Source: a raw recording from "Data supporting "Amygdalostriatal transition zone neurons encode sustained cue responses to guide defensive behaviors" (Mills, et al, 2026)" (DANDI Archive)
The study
The authors record neurons of the amygdalostriatal transition zone (ASt), between the amygdala and the tail of the striatum, in freely moving mice, to ask how they represent reward and threat cues and how this relates to defensive behaviour.

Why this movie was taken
It is one trial (imaged trial 2 of 30) from a collection of trials in trained and unpaired control mice, not selected for what it shows. Male Drd1a-Cre mouse 6865, trained on one reward tone and one shock tone; Drd1a-expressing ASt neurons carry a calcium indicator (not named) that brightens with activity. One-photon head-mounted Miniscope. Left: fluorescence, mostly out-of-focus glow, fixed contrast. Right: change from each pixel's baseline (30th percentile of the clip), smoothed over 2 px and 3 frames, diffuse background and sensor stripes removed; active cells would be bright spots, paired light and dark edges are residual motion. 159 frames over 0 to 21.06 s (about 0.13 s apart), 2 raw frames averaged each; motion-corrected by the authors, no bleaching correction. Scale unknown. Shock-predicting tone starts at 8.5 s (nominally 10 s); shock or reward delivery not logged. Mouse in reward port 0.0 to 0.5 and 15.9 to 17.1 s; tracked body speed is highest at about 18.8 to 19.9 s.

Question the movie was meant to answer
Does fluorescence change during the trial, where and when, and how does any change relate to the tone, the mouse's movement or image motion?

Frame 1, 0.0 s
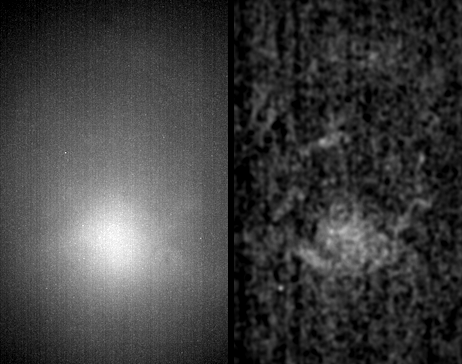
The neurons in view are Drd1a-expressing cells of the amygdalostriatal transition zone, probably mostly GABAergic spiny projection neurons, as in neighbouring striatum. Such cells generally rest hyperpolarised and fire sparsely, when convergent cortical and thalamic input depolarises them; dopamine acting on D1 receptors can raise their responsiveness and help reshape their synapses during learning. Spiking opens voltage-gated calcium channels, and the indicator brightens as calcium rises, then fades more slowly than the spikes themselves. The trial asks whether a tone this mouse has learned to associate with shock recruits these neurons, and whether any response can be separated from movement.

The tone is still 8.5 s away and the mouse is in the reward port, so any activity now could reflect reward seeking or consumption, but not this cue. Pooled fluorescence from out-of-focus cells and neuropil dominates the raw view. Above baseline, a broad, mottled elevation overlies the brightest tissue, with a few elongated streaks around it, but no clear cell-body-sized group of active neurons. The elevation may be summed neuropil calcium, or early fluorescence not yet bleached; the streaks are probably displaced vessel or tissue edges. The tiny isolated point is too sharp to call a neuron with confidence.

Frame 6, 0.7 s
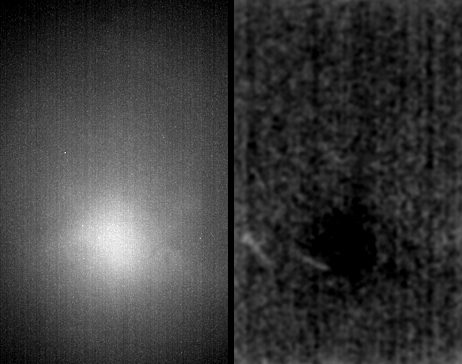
The Drd1a neurons give no clear sign of a coordinated change in firing here, although the broad signal over the brightest tissue flips. It stays above baseline through 0.5 s, then turns into a deficit at 0.7 s, just after the mouse leaves the port. The raw glow at 0.7 s is only modestly dimmer, about as bright as it was at 0.3 s when the elevation was still present, so the time-smoothed deficit probably borrows from a dimmer neighbouring frame. Pooled calcium normally falls over several tenths of a second or longer as cells clear it and the indicator unbinds, and the glow is already flickering by several per cent from frame to frame. Neither change should be read as inhibition on leaving the port.

This flicker weakens the suggestion of neuropil calcium, and gradual bleaching cannot explain it either. Two thin oblique streaks sharpen beforehand and outlast the flip; they are probably slightly displaced vessel or tissue edges, since neither has a cell body's shape. The isolated point has faded by 0.3 s, as brief sensor noise would after smoothing.

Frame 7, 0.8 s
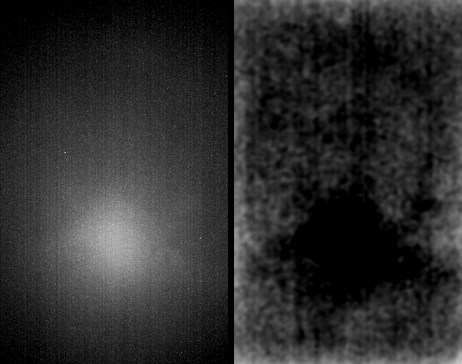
The Drd1a neurons cannot have fallen silent in the way this dimming suggests: the raw glow loses about a quarter of its recorded brightness across the whole field between 0.7 and 0.8 s, including tissue far from its centre. Sparsely firing cells have little ongoing activity to lose, and the indicator would unbind calcium too slowly for so uniform a fall. The glow keeps its position and shape, so that one common dimming factor accounts for nearly all of the change. That argues against a large sideways brain shift and favours less excitation or collected light, perhaps a brief illumination fault; a focus change remains possible.

The below-baseline area widens over the brightest tissue, where a shared loss of light removes most signal, while the paler borders probably come from background removal rather than active cells. The mouse left the port about 0.3 s before this drop, so the two are not tightly locked. No cell-body-sized transient stands out.

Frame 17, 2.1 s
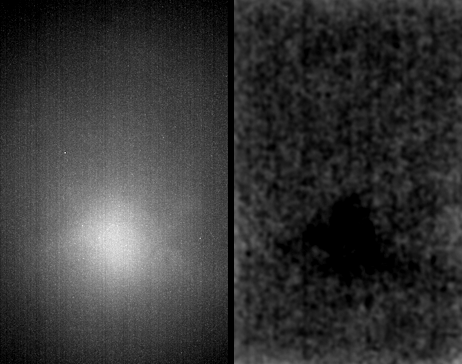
The Drd1a neurons still show no separable activity; what changes is how much light reaches the sensor. The whole-field glow recovers only partly by 1.2 s, dims again around 1.3 to 1.5 s, then settles from 1.6 to 2.1 s at a level still about a tenth below the opening frames. Synchronous firing could raise calcium this quickly, but sparsely active cells would be unlikely to lose and regain signal together twice across the whole field. The repeat favours unstable illumination or light collection, and by the second dip the mouse has been out of the port for most of a second, so leaving it is a poor explanation.

The below-baseline area widens to nearly the same outline in both dips, as expected if it follows tissue brightness. The smaller deficit that remains over the brightest tissue at 2.1 s is not just smoothing, because the raw glow itself stays dimmer everywhere. A slow fall in neuropil calcium or a small focus change cannot be excluded, but neither is needed. No cell-body-sized transient appears, and the tone is still more than 6 s away.

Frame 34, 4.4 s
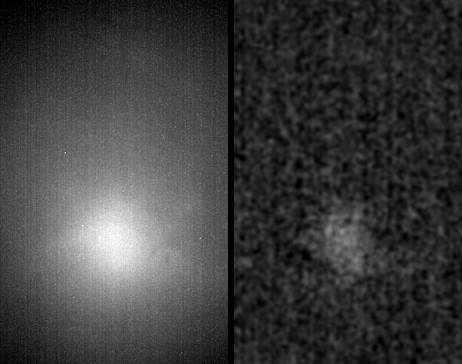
The Drd1a neurons still give no activity that can be separated from unstable light. From 2.1 to 4.1 s the whole field stays dim on average and flickers: it loses about a fifth of its brightness for a single frame at 2.8 s, is brighter again at 2.9 s, stays low from 3.1 to 3.7 s, and dips once more at 4.1 s. It then rises by about a fifth within one frame at 4.3 s, keeping its place and shape. Synchronous firing can lift calcium quickly, but it would have to involve nearly all the tissue in view and then be erased just as fast, and a change in blood absorption would normally take longer.

The mouse's tracked body is almost still through much of this stretch, so walking does not drive the flicker, though small head movements are not measured. The deficit over the brightest tissue lasts through 4.1 s because the light stays low, and time smoothing keeps it wide even beside bright single frames.

By 4.4 s a weak, diffuse elevation replaces it, probably restored light. No cell body stands out, and with the tone 4 s away this is not a cue response.

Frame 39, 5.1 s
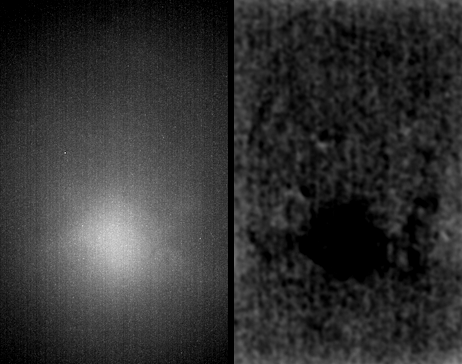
The Drd1a neurons probably did not change their firing enough to explain this interval; the light fails again. From 4.4 to 4.8 s a weak elevation over the brightest tissue strengthens slightly while keeping its outline. Slow neuropil calcium could do this, but so could a small rise in light, and tissue at ordinary brightness should sit somewhat above a 30th-percentile baseline anyway.

The raw glow then dims slightly at 4.9 s and strongly at 5.1 s, across the whole field and without shifting. Calcium clearance and indicator unbinding would normally leave a slower tail, and silencing sparsely firing cells could not remove so much of the glow, so lost excitation or collection remains the best explanation. Any neuropil signal present would now be hidden.

Small light-dark pairs beside the deficit suggest slight tissue displacement or vessel edges, not active cell bodies. With the tone 3.4 s away, none of this is a cue response.

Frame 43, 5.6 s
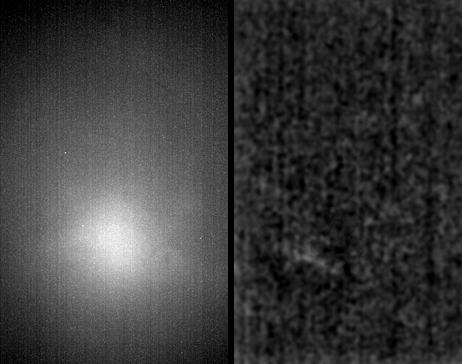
The Drd1a neurons still show no firing that can be separated from changes in light and position. The raw glow recovers from 5.1 to 5.3 s, loses about a tenth of its brightness at 5.5 s and mostly regains it at 5.6 s. The deficit over the brightest tissue shrinks, returns smaller and then disappears. Calcium pooled across many cells would be unlikely to reverse this often within half a second, so unstable light remains the best explanation.

Tissue displacement is now clearer. A thin oblique streak beside the brightest tissue is strongest around 5.2 to 5.3 s with a dark edge of similar strength along one side, and smaller pairs nearby have their light and dark sides in a similar order. This suggests that vessels or tissue borders moved together slightly and largely returned by 5.6 s. The weak remaining streak could include a neuronal process, but its earlier pairing favours motion. Head movement may disturb both position and light delivery, though this is a guess. The tone is still 2.9 s away.

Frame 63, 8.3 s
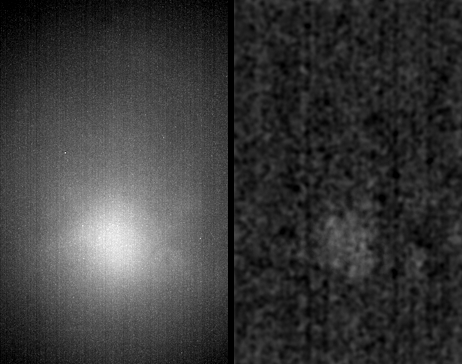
The Drd1a neurons give no broad signal of their own before the tone: the elevation over the brightest tissue waxes and wanes with the brightness of the whole field. It returns by 5.7 s, weakens around 6.4 to 6.5 s, is strong from 6.9 to 7.2 s, fades through 7.9 s and is slightly stronger at 8.3 s. The roughly one-second fade has a pace that would suit neuropil calcium clearing after shared input. However, tissue well away from the bright centre dims over the same frames, and its brightness predicts the centre to within about 1 per cent, which favours small changes in light.

The oblique streak is stronger at 6.0 s, so the tissue had not fully settled by 5.6 s. A compact spot remains on it at 6.5 s, which fits the same displaced edge. Another beside the brightest tissue lasts only about 0.3 s around 7.3 to 7.5 s, and a fainter one appears at 8.3 s; none shows a fast rise and slow decay. With the tone still 0.2 s away, this fluctuating baseline means that a later broad elevation alone would not show cue recruitment.

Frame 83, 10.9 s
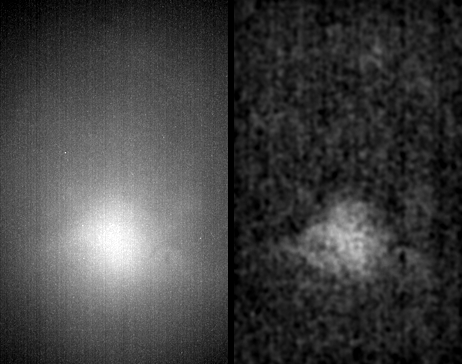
The Drd1a neurons show no response that can be tied to the start of the shock-predicting tone at 8.5 s. Auditory cortical and thalamic input reaches neighbouring tail striatum and could raise spiking and calcium within 0.2 s, and the elevation over the brightest tissue is stronger at 8.7 s. However, it was already growing by 8.3 s, and the rest of the field brightens with it by as much as such changes in light predict, so nothing is left over in the centre for shared calcium to explain.

Around 9.5 to 9.6 s the raw glow dims across the field and the elevation becomes a deficit, then by 10.0 s it returns stronger. It weakens at 10.5 s and is strong again at 10.9 s, when the raw glow is also bright. Each swing again follows the whole field.

A streak beside the deficit persists into 10.5 s, and a small dark patch lies on the opposite side at 10.0 and 10.9 s, so the tissue probably shifted too. An orienting or defensive head movement might cause this, but that is a guess. No separate cell body rises and decays after the tone.

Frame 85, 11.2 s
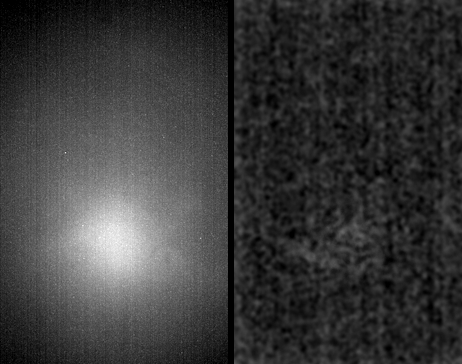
The Drd1a neurons probably did not produce this rapid loss by falling silent 2.7 s into the shock tone. The elevation over the brightest tissue weakens slightly by 11.1 s and is almost gone at 11.2 s, when the raw glow also dims well beyond that tissue without shifting. Inhibition, for example from local interneurons, could stop spiking quickly, but calcium clearance and indicator unbinding would normally leave a slower tail. Less excitation or collected light fits better, as in the pre-tone dips, and three-frame smoothing may mix bright and dim moments, so the near-baseline level at 11.2 s is not proof that neuropil calcium has returned to rest.

The small dark patch beside the elevation persists at 11.1 s and then disappears, so some of the tissue displacement may have reversed. The faint oblique band left behind is probably residual motion or uneven cancellation; a neuronal process is possible. No cell body keeps its signal through the dimming, which would have been better evidence of recruitment by the cue.

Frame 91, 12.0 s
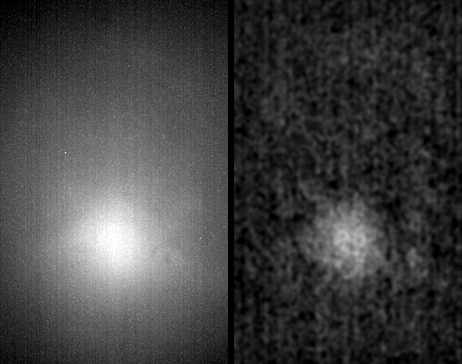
The Drd1a neurons could be active during this stretch of the shock tone, but the light loss and rebound hide any shared response. The elevation gives way to a deep deficit at 11.3 s, which shrinks at 11.5 s while the raw glow is still dim, then becomes an elevation at 11.6 s as the glow brightens within one frame. Synchronous spiking can raise calcium quickly, but a dip and rebound across the field fit lost and restored light better, as before the tone.

From 11.6 to 12.0 s the elevation holds with only modest variation. Sustained neuropil calcium driven by the tone could contribute, but so could steady restored light. The deficit was oblique and ragged, whereas the elevation is rounder, so a small focus or tissue shift probably accompanied the light change.

A compact spot beside the brightest tissue emerges by 12.0 s from a vague brightening at 11.9 s. It could be a neuron beginning a transient, but needs a separate rise and decay to distinguish it from motion or noise.

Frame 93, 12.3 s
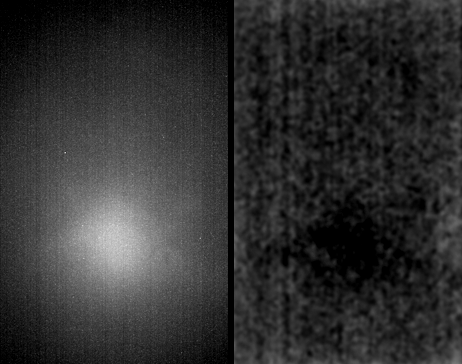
The Drd1a neurons probably did not stop firing together 3.8 s into the shock tone; the light fails again. The raw glow is still bright at 12.1 s and dims across the whole field by 12.3 s without shifting, while the elevation over the brightest tissue fades and becomes a deep deficit. The fade at 12.1 s, ahead of the raw dimming, is probably three-frame smoothing mixing in the dim moment, not neuropil calcium starting to clear. Calcium bound to the indicator should have left a slower tail, so the elevation held since 11.6 s cannot be credited to the cue.

The compact spot beside the brightest tissue is already lost at 12.1 s. A neuron's calcium transient would normally decay more slowly, which weakens the suggestion that it was a cell, although the light loss could have hidden a faint one. A short light streak with dark patches beside it near the deficit at 12.3 s probably marks slight tissue displacement.

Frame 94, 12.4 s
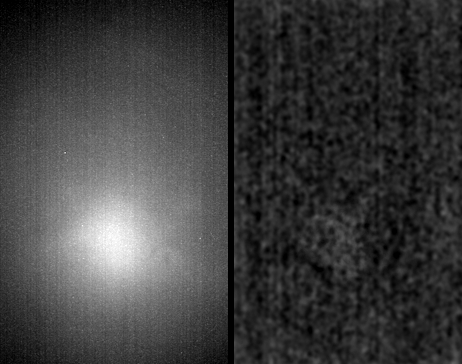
The Drd1a neurons most likely kept whatever calcium they had through this dip, because the light returns within one frame, 3.9 s into the shock tone. The raw glow regains its brightness across the whole field by 12.4 s without changing place or shape, so the raw dimming lasted only about 0.13 s. About a fifth of the recorded brightness was lost and restored. A real pause followed by a volley would not erase and rebuild that much fluorescence so briefly, and it would have to involve sparsely firing cells everywhere at once.

A weak, mottled elevation replaces the deficit over the brightest tissue. Smoothing still mixes in the dim frame, so its weakness says little about neuropil calcium or the cue.

A thin dark oblique band now borders the elevation, probably because a vessel or tissue edge shifted slightly. The grain within the elevation contains no distinct cell body, and the earlier compact spot does not return, further weakening the case that it was a neuron.

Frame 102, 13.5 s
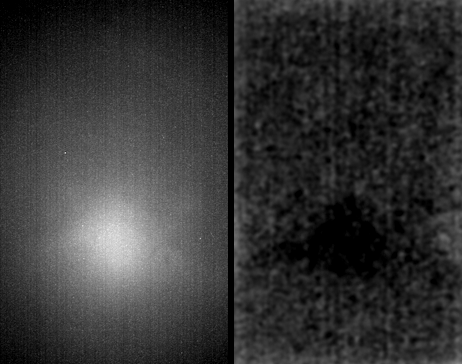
The Drd1a neurons show no progressive recruitment as the shock tone continues. The elevation over the brightest tissue is strong again by 12.5 s and stays up through 13.1 s with only small variation, much as it did between the earlier dips. This quick return supports the view that calcium was not really lost at 12.3 s. The plateau could include sustained neuropil calcium driven by the tone, but tissue at ordinary brightness would also sit above a baseline lowered by repeated dim frames.

The elevation is nearly gone at 13.3 s, with the raw glow slightly dimmer, and is a deep deficit by 13.5 s, when the glow has dimmed across the field without shifting. Calcium would normally clear with a slower tail, so lost light again fits better than inhibition 5 s into the tone.

A compact spot in the pale border beside the deficit at 13.5 s might be a cell, but uneven background removal or displaced tissue is likelier. The short streak along the elevation's edge at 12.9 to 13.1 s is too straight and narrow for a cell body.

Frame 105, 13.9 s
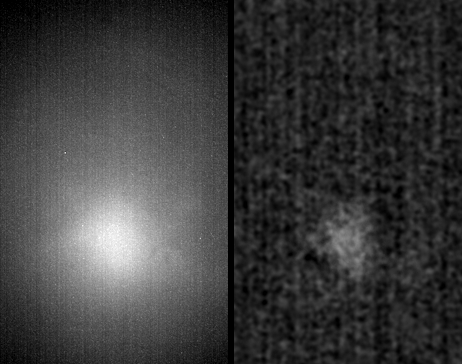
The Drd1a neurons could be adding calcium signal 5.4 s into the shock tone, but returning light explains this rise better. The raw glow regains brightness across the whole field between 13.5 and 13.7 s and is about as bright or slightly brighter at 13.9 s, keeping its place and shape. This recovery is more gradual than the one-frame return at 12.4 s, and a synchronized volley could raise calcium at this pace. But it would have to involve nearly all the tissue in view, and it begins from a dip too abrupt for calcium clearance.

Over the brightest tissue the deficit breaks up at 13.6 s, is a faint elevation at 13.7 s and a clear one at 13.9 s, with three-frame smoothing stretching the change. The compact border spot fades with the deficit, supporting uneven background removal over a cell. A small dark patch along the elevation's edge probably marks slight tissue displacement. No single neuron stands out.

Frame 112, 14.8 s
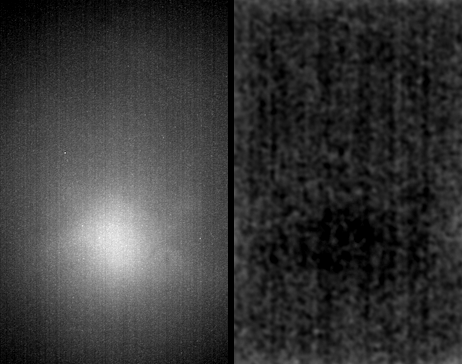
The Drd1a neurons show no decline of their own late in this interval; the fade 5.5 to 6.3 s into the shock tone follows the light. The elevation over the brightest tissue is strongest at 14.0 s, still clear at 14.4 s, weaker at 14.5 s and faint at 14.7 s. Its pace could suit neuropil calcium clearing as shared input wanes. But the raw field is itself dim at 14.5 s, only partly recovers at 14.7 s and falls again at 14.8 s, and the brightness of surrounding tissue predicts the centre to within about 1 per cent throughout.

By 14.8 s the raw glow is dimmer well beyond its centre, without shifting, and a shallow, broad deficit with pale borders has replaced the elevation. The field-wide extent, more than its speed, argues against inhibition. The dark patch at the elevation's edge is gone by about 14.1 s, so the slight tissue displacement probably reversed. No cell body rises and decays separately.

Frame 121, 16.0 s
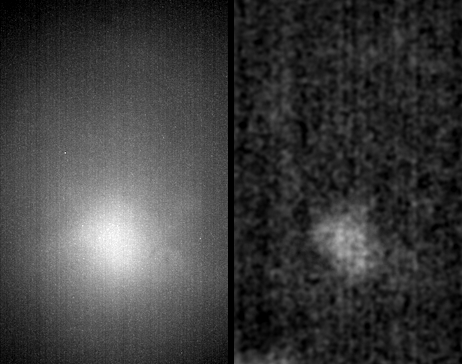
The Drd1a neurons show no calcium rise separable from returning light as the mouse approaches and enters the reward port. The deficit over the brightest tissue deepens to 15.2 s, shrinks through 15.7 s and has become a clear elevation by 16.0 s, just after port entry at 15.9 s. Three-frame smoothing cannot stretch the recovery this far, and its pace would suit calcium building with approach or reward expectation. However, the raw glow dims and recovers well beyond its centre without shifting, and the surrounding tissue predicts the centre's brightness closely. The rise also begins before entry, and similar elevations appeared away from the port.

This dim spell lasts about a second, longer than most earlier dips, so light loss here is not limited to single-frame flicker. A thin, curved dark mark away from the elevation at 16.0 s may reflect slight tissue or vessel displacement. No separate cell body brightens as the mouse enters the port.

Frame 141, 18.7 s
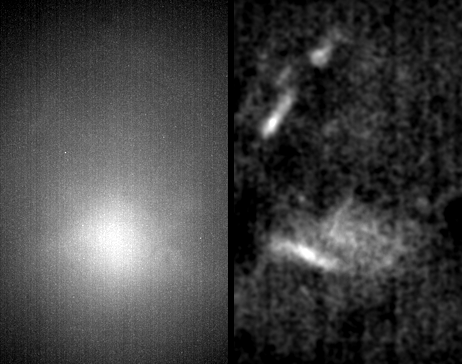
The Drd1a neurons may give their first local response of the trial here, just as the shock tone reaches its nominal end at 18.5 s. Until then the change is modest: a narrow streak beside the brightest tissue emerges from 16.4 s during port occupancy, strengthens to 17.3 s and weakens by 17.7 s, with a faint distant pair of lines that comes and goes. The same near streak also appeared earlier in the trial, so it is probably an edge that shifts.

At 18.5 s a distant oblique streak and a compact, roughly round spot in line with it appear within one frame, and the near streak intensifies one frame later. Such a step suits calcium entering cells or processes together, for example after a shock, though delivery was not logged. In neighbouring ventral tail striatum, 45 of 163 D1R neurons responded to footshock, and some also to movement onset [PMC9897731]. A small sideways shift of the baseline image does not reproduce these shapes.

However, tracked speed jumps at about this time, and dark margins appear, so a focus change or local deformation could still produce them. The broad elevation, weaker at 17.7 s, spreads as the whole field brightens slightly.

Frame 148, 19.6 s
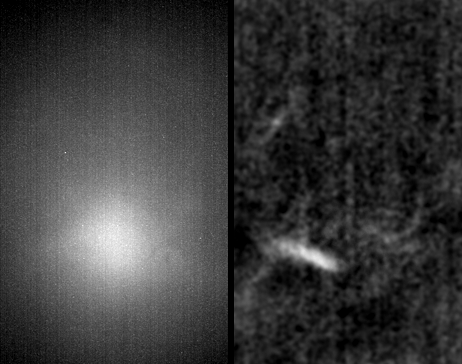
The Drd1a neurons or their processes could still be shedding calcium after the tone's nominal end, because all three local signals now fade at their own pace. The near streak peaks around 18.9 s, holds to 19.2 s and has lost about a third by 19.6 s. The distant streak falls to about a third of its peak by 19.2 s but is still visible, and is faint by 19.6 s. The compact spot halves in roughly half a second and is gone by 19.2 s. A one-frame rise followed by a fade over half a second to a second is the shape expected of a calcium transient, and the spot is the most cell-like of the three.

The streaks' long, straight shapes also suit vessel or tissue edges brightened by displacement, focus or altered blood absorption while the mouse moves fast, and a faint line that extends from one end of the near streak supports that. The differing time courses rule out one rigid shift, but fit either several sources or local deformation.

The broad elevation lasts to 19.3 s and vanishes by 19.6 s as the raw glow dims, so light loss again explains it best. The near streak outlasts it, showing a local source, whether neuronal or not.

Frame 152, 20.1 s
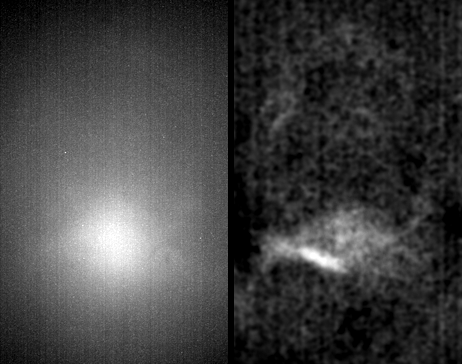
The Drd1a neurons show no new shared rise after the burst of movement; returning light explains the broad change. The elevation over the brightest tissue is nearly absent at 19.7 s, emerges by 19.9 s and is clear by 20.1 s as the raw glow brightens without changing shape. Movement-related input could raise neuropil calcium at this pace, but the whole field brightens together, as it did after earlier dims.

The near streak persists at about two-thirds of its peak while its bright part becomes shorter. A slow indicator decay within processes could look like this, though a vessel or tissue edge that stays displaced would too. The distant streak goes on fading toward baseline, leaving a thin, faint line. The compact spot does not return.

The distant signals have therefore followed a single rise and decay, as a transient would, while the near streak's persistence is more like a lasting displacement, or a longer response. The movie does not settle which.

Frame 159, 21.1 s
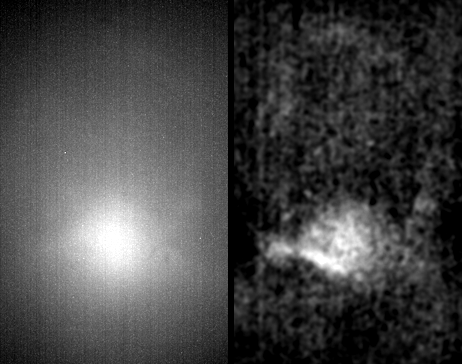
The Drd1a neurons end the trial without shared activity that can be assigned to them. The elevation over the brightest tissue holds with small variations to 20.8 s, then strengthens and becomes rounder by 21.1 s as the whole field brightens by about 8 per cent to its highest level of the trial. Neuropil calcium could build at this pace, but the centre rises no more than the surrounding tissue predicts, so a gain in light is the better reading. The coarser grain at the end probably reflects fewer frames to average, not newly active cells.

The near streak outlasts the burst of movement, falling to a little over half its peak in about two seconds and separating from a fainter patch at one end. Slow calcium decay in processes is possible, as is a vessel or tissue edge that has not returned to its baseline position. The distant line and the dark patch below the streak fade, so displacement has partly relaxed.

Across the trial, broad fluorescence changed with the light, before, during and after tone onset. The most neuron-like local change came at the tone's nominal end, not its start. Cue recruitment is neither shown nor excluded.

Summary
Drd1a neurons of the amygdalostriatal transition zone probably resemble striatal projection neurons: mostly quiet, spiking when convergent input depolarises them, with calcium then brightening the indicator. In this trial their pooled glow mainly reports unstable light. It dimmed across the field and recovered repeatedly, staying low from 0.8 to 4.1 s with deep dips at 0.8, 1.3, 2.8 and 4.1 s, and dipping again at 5.1, 9.6, 11.3 to 11.5, 12.3, 13.5, 14.8 to 15.7 and 19.6 s. The fastest changes took about 0.13 s and removed up to a quarter of the recorded brightness, too abrupt for calcium clearance. Surrounding tissue predicted the brightest tissue to within about 1 per cent, so even its slower swells need no neuropil calcium. Four other mice of the dataset lacked such frequent jumps.

The main local event came at 18.5 s, the tone's nominal end. A distant streak and a compact spot appeared within one frame and faded over about half a second to a second, and the streak beside the brightest tissue stepped up one frame later and lasted to 21.1 s. This could be a calcium response to the outcome, tissue deformation as the mouse burst into movement, or both.

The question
The movie answers this partly. Fluorescence clearly changes, across the whole field, but those changes occur before, during and after tone onset, and even while the tracked body was almost still near 2 to 4 s, so they follow light rather than tone or walking. No local rise follows tone onset at 8.5 s; the elevation near 8.7 s was already growing by 8.3 s and matched the field. Local change is instead concentrated at 18.5 to 21.1 s. Its fast rise and slow fade suit calcium, and a small sideways shift of the image does not reproduce it, but it coincides with the fastest tracked movement and with dark margins. In neighbouring ventral tail striatum, many D1R neurons respond to footshock and some to movement onset [PMC9897731]. Because shock delivery is not logged, this trial cannot separate outcome, movement and image motion, and cue recruitment is neither shown nor excluded.

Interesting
1. In another trained mouse of the dataset (6915), a round, cell-like spot rises at the same point of its shock tone, about 10 s after onset, and fades over one to two seconds. The distant signals here may be the same kind of outcome response. Confidence is high on timing and low to moderate on a neural source. Aligning all 30 trials to tone end, with logged shocks, would test it.

2. The streak beside the brightest tissue recurs at nearly the same place at 0.0 to 0.7, 5.2 to 6.8, 9.5 to 10.5 and from 16.4 s, in and out of the port, before strengthening about threefold at 18.7 s. An edge that shifts with head posture could explain the weak episodes, yet active processes could add to the last. Confidence is high that it recurs and low on cause. Vessel maps and a calcium-insensitive fluorophore would help.

3. The distant streak, spot and near streak start within about one frame but fade at different rates. One rigid shift cannot do this; separate active cells or local deformation can. Confidence in excluding a rigid shift is high. Head accelerometry and non-rigid registration should shrink the signals if they are deformation.

